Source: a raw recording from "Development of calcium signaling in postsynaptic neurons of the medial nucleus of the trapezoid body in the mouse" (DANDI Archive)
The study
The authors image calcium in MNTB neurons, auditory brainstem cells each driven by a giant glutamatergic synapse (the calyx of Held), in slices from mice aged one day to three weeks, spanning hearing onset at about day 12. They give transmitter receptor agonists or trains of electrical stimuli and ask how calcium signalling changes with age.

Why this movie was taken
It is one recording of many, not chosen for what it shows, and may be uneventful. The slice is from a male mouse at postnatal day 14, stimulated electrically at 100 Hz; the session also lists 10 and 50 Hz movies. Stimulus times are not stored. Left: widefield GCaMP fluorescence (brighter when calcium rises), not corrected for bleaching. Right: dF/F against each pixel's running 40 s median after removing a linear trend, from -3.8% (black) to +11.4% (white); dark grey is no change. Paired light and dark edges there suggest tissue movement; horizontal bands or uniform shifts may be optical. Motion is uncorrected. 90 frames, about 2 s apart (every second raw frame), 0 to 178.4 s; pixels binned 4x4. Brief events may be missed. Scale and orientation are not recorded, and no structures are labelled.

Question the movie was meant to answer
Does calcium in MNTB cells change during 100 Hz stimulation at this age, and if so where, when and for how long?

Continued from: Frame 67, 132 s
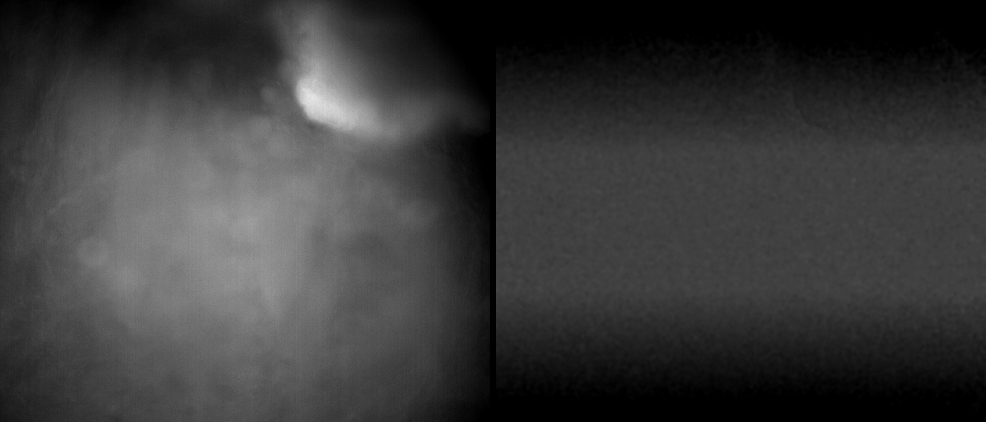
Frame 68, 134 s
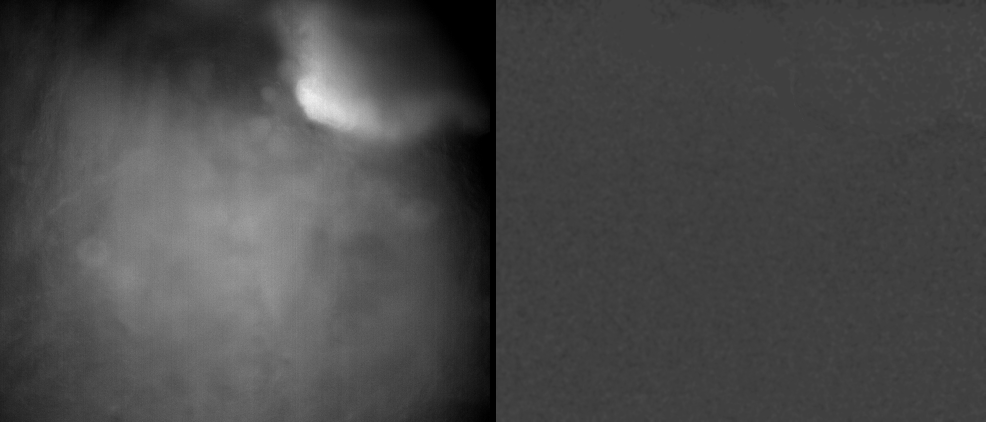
The MNTB neurons are still at their calcium baseline at 134 s, now across the whole visible slice. The somata shaded at 132 s, including those beside the bright structure, return to baseline without overshooting it, and neither they nor the ring-shaped cell stand out from the neuropil in GCaMP or dF/F. A strong, sustained train hidden by the shading would probably have left some rounded, soma-shaped signal, because calcium extrusion and GCaMP's own unbinding take time. A small or brief entry could already have cleared.

Cells and cell-free areas recover together within one sample, as they did at 74 s, which again favours an optical cause over calcium leaving and re-entering cells. The bright structure's outline is almost lost in dF/F, so no new displacement is evident. The smooth patches over it and over the dimmed tissue beside it probably reflect the running median following a slow drift, so flatness there is weaker evidence of quiet than in the middle of the slice.

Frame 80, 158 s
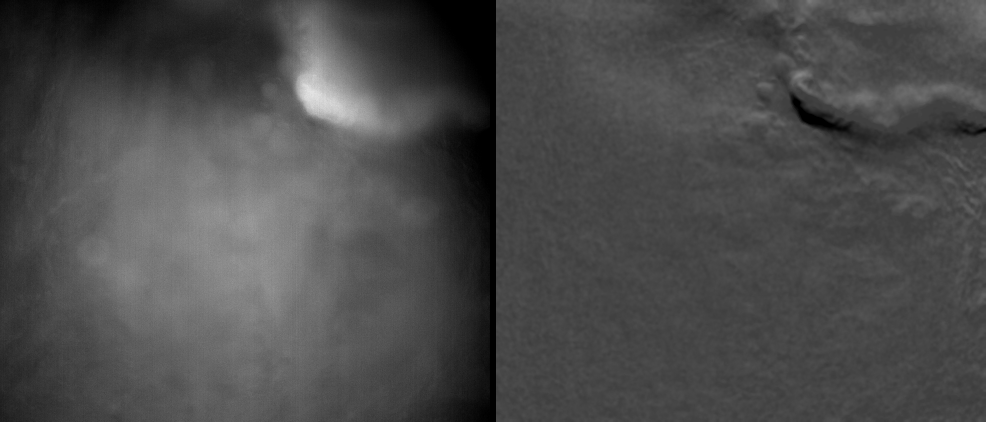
The MNTB neurons beside the bright structure are displaced again, and none shows a convincing calcium response. The structure's border turns light by 142 s, weakens by 150 s, then reverses to faintly dark at 154 s and strongly dark with a light inner edge at 158 s. In GCaMP it slides by about a fifth of a soma width between 146 and 158 s, and the middle of the slice moves the same way by about half as much, so the tissue is pulled along. The two nearby somata become pale and edge-paired with the border, while textured tissue beyond it goes from dark streaks to pale ones. Calcium entry would raise each soma from rest, not reverse sign with a neighbouring edge.

The ring-shaped soma has gradually become softer in GCaMP, without brightening in dF/F, so slow defocus or bleaching is eroding the view of the cells. The faint, diffuse lightening beside the structure comes with a field-wide rise of less than half a percent, so it outlines no soma.

The palest patch farther along the border overlaps a rounded, soma-like profile and is the best candidate for calcium entry here. However, it was dark at 142 to 146 s and lightens as the border darkens, so displacement is likelier. Whether stimulation caused the movement remains unknown.

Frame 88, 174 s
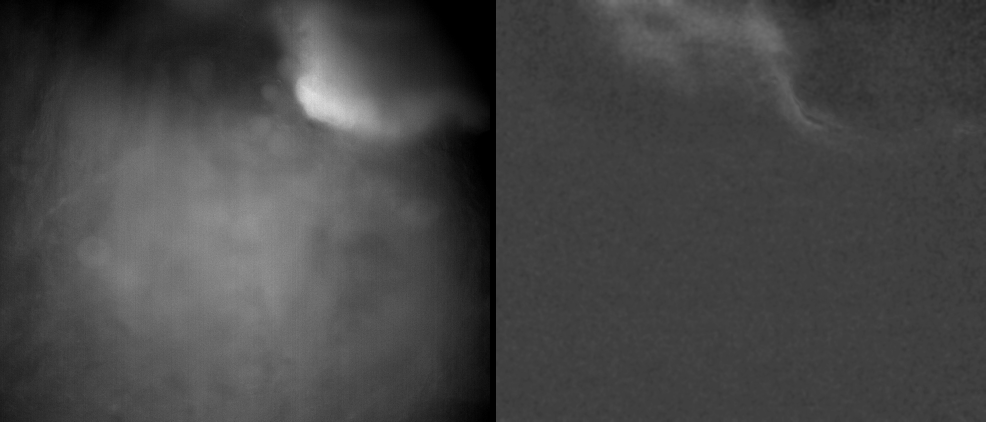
The MNTB neurons remain at their calcium baseline through 174 s. The ring-shaped soma and its neighbours keep their contrast with the neuropil in GCaMP, and no soma brightens as a whole in dF/F, so this stretch also lacks the lingering signal expected from a strongly driving train. The whole field dims by about 1% between 158 and 164 s and then steadies, in somata and neuropil alike, which points to the light rather than to calcium.

The palest soma-like patch at 158 s fades alongside the structure's dark border and the edge-paired marks on nearby somata, all nearly gone by 168 s. Over the same seconds the border and the middle of the slice slide roughly half-way back in GCaMP, and the running median adopts the rest. That shared timing supports displacement over calcium entry.

A new, patchy lightening of about a percent or two grows in dF/F from about 166 to 174 s, in the dimmed tissue beside the structure and along its flank. GCaMP does not brighten there: its signal stays level while the surrounding tissue goes on fading. The lightening is therefore probably made by removing too steep a fading trend from tissue that lost its light earlier, and it gives no support for a slow neuropil or glial calcium rise.

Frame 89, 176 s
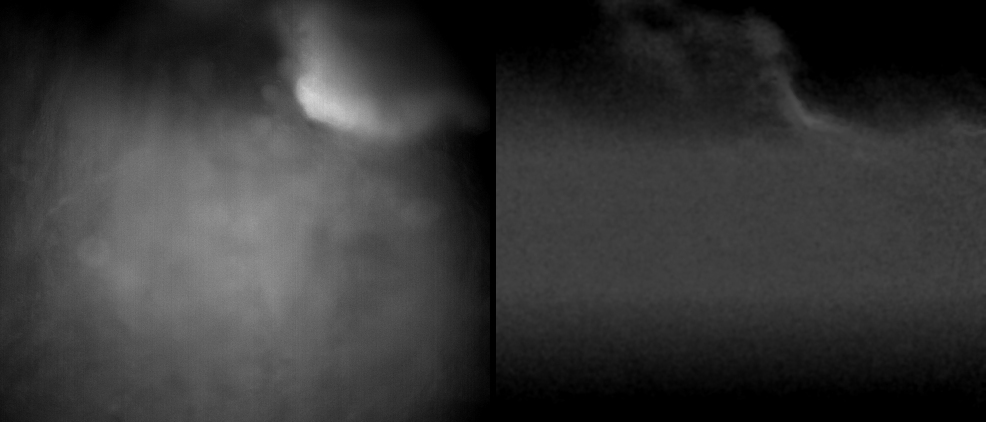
The MNTB neurons in the middle of the slice stay at their calcium baseline between 174 and 176 s. The ring-shaped soma lies within this readable zone and keeps its GCaMP contrast with the neuropil, and no cell there brightens as a whole in dF/F.

Above and below it, cells, neuropil and cell-free areas dim together within one sample, beyond the 3.8% display limit at the extremes. Separate cells extruding calcium could not produce that shared, straight-edged loss, so this is probably the banding of 72 and 132 s again. Somata beside the bright structure lie at its edge, where a small calcium rise could be hidden.

The patchy lightening beside the structure and along its flank remains paler than its surroundings in dF/F. It still outlines no soma, and GCaMP dims there along with the rest of the band, so nothing suggests calcium entering or leaving neuropil or glia. The thin dark line inside the structure's border disappears, consistent with slight further movement.

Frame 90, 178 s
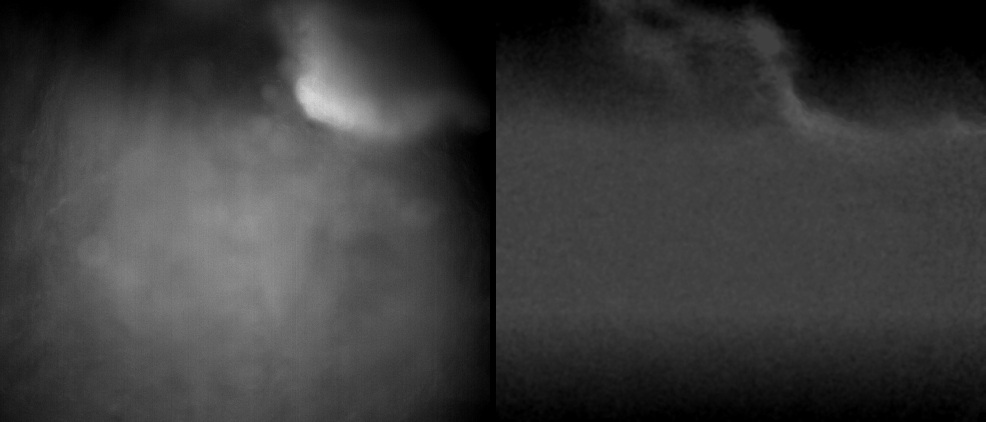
The MNTB neurons end the recording without a calcium rise: no cell brightens as a whole in dF/F, and the ring-shaped soma is still visible against the neuropil in GCaMP. Its contrast has, however, fallen by more than a third since the start, slowly and throughout, as bleaching or defocus would do, so the cells are now poorer witnesses. The shading lasts a second sample, unlike at 72 and 132 s, but its straight edges retreat both above and below the middle zone. Cells and cell-free areas lighten together as they do so, which still favours an optical cause over calcium re-entry. The pale tissue beside the structure and its flank stand out a little more as the shading lifts, again without outlining a soma.

Across the movie, no soma shows a calcium rise that can be assigned to 100 Hz stimulation, so its place, timing and duration cannot be given. Efficient clearance and small entry per spike at P14 could explain this, but so could a train that failed to recruit these calyces, weak indicator signal or a response missed between samples. With stimulus times unknown, this is not evidence that the synapses were silent.

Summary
MNTB principal neurons are driven by calyces of Held. From other work, calyceal glutamate makes the soma spike; calcium enters mainly through AMPA and NMDA receptors and secondarily through voltage-gated channels (PMC3289649), and buffers, pumps and exchangers clear it. A 100 Hz train should raise somatic calcium if entry outpaces clearance.

Here the identifiable somata, including a ring-shaped cell, show no calcium rise from 0 to 178 s. The tissue shifts between 28 and 32 s, by about half a soma width at the bright structure (probably an electrode or tissue edge) and much less far from it. The pale patch beside the structure at 52 to 66 s is not matched by a local rise in GCaMP. That tissue darkens from 66 s and stays dim. A probable gas bubble is in view by 70 s and gone by 84 s; it pushes the border, which has recoiled by about 82 s. At 66 s the rest of the slice brightens almost uniformly by about 0.7%, fading within several seconds. The contact zone moves again, slightly at 102 to 122 s and more at 142 to 158 s, then slides partly back. Slice-wide banding, most clearly at 72, 132 and 176 to 178 s, crosses cells and cell-free areas, so it is probably optical. The patchy lightening from 166 s is also absent from GCaMP.

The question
The movie does not answer the question: no calcium change can be assigned to 100 Hz stimulation, so no place, onset or duration can be given. The clearest quiet evidence is the middle of the slice at 74 s, where dF/F is almost uniform and no soma stands out. In another P14 slice recorded at 100 Hz, two somata do rise abruptly for several seconds, by about four times the largest excursion at any middle soma here, so a response of that size should have been seen. Signals near the bright structure are unreliable because of displacement, shading and the way dF/F was computed.

A strong, lingering somatic response is unlikely in the readable zone. Small or brief entry, failed calyx recruitment, weak indicator or a missed response remain possible, and stimulus times are unknown.

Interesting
1. One soma appears ring-shaped, with a dimmer centre, and its contrast with the neuropil falls steadily by more than a third. Nuclear exclusion of GCaMP could explain the ring, and bleaching or focus drift the fading; confidence is moderate. Confocal stacks with a nuclear dye would test the first, and refocusing the second.

2. Tissue beside the structure stays dim after the probable bubble leaves. A rounded soma there was already losing contrast after the 28 to 32 s shift and is hardly distinct at 178 s. The tissue was probably pushed out of focus, but cell damage or indicator loss is possible. Confidence is high that dimming persists, low about its cause. Refocusing, a viability dye and a calcium-insensitive marker would separate these.

3. The field-wide rise at 66 s begins within one sample as the shadow enters and then fades, as a train response might. It is nearly uniform and no soma exceeds the neuropil, and a similar step of about 1% occurs in another P14 slice while a rounded shadow is in view, so light redirected by a bubble fits better. Diffuse calcium entry blurred by scatter remains possible; confidence is low. Recording the stimulus trigger, a calcium-insensitive colour channel, and glutamate receptor block would decide.

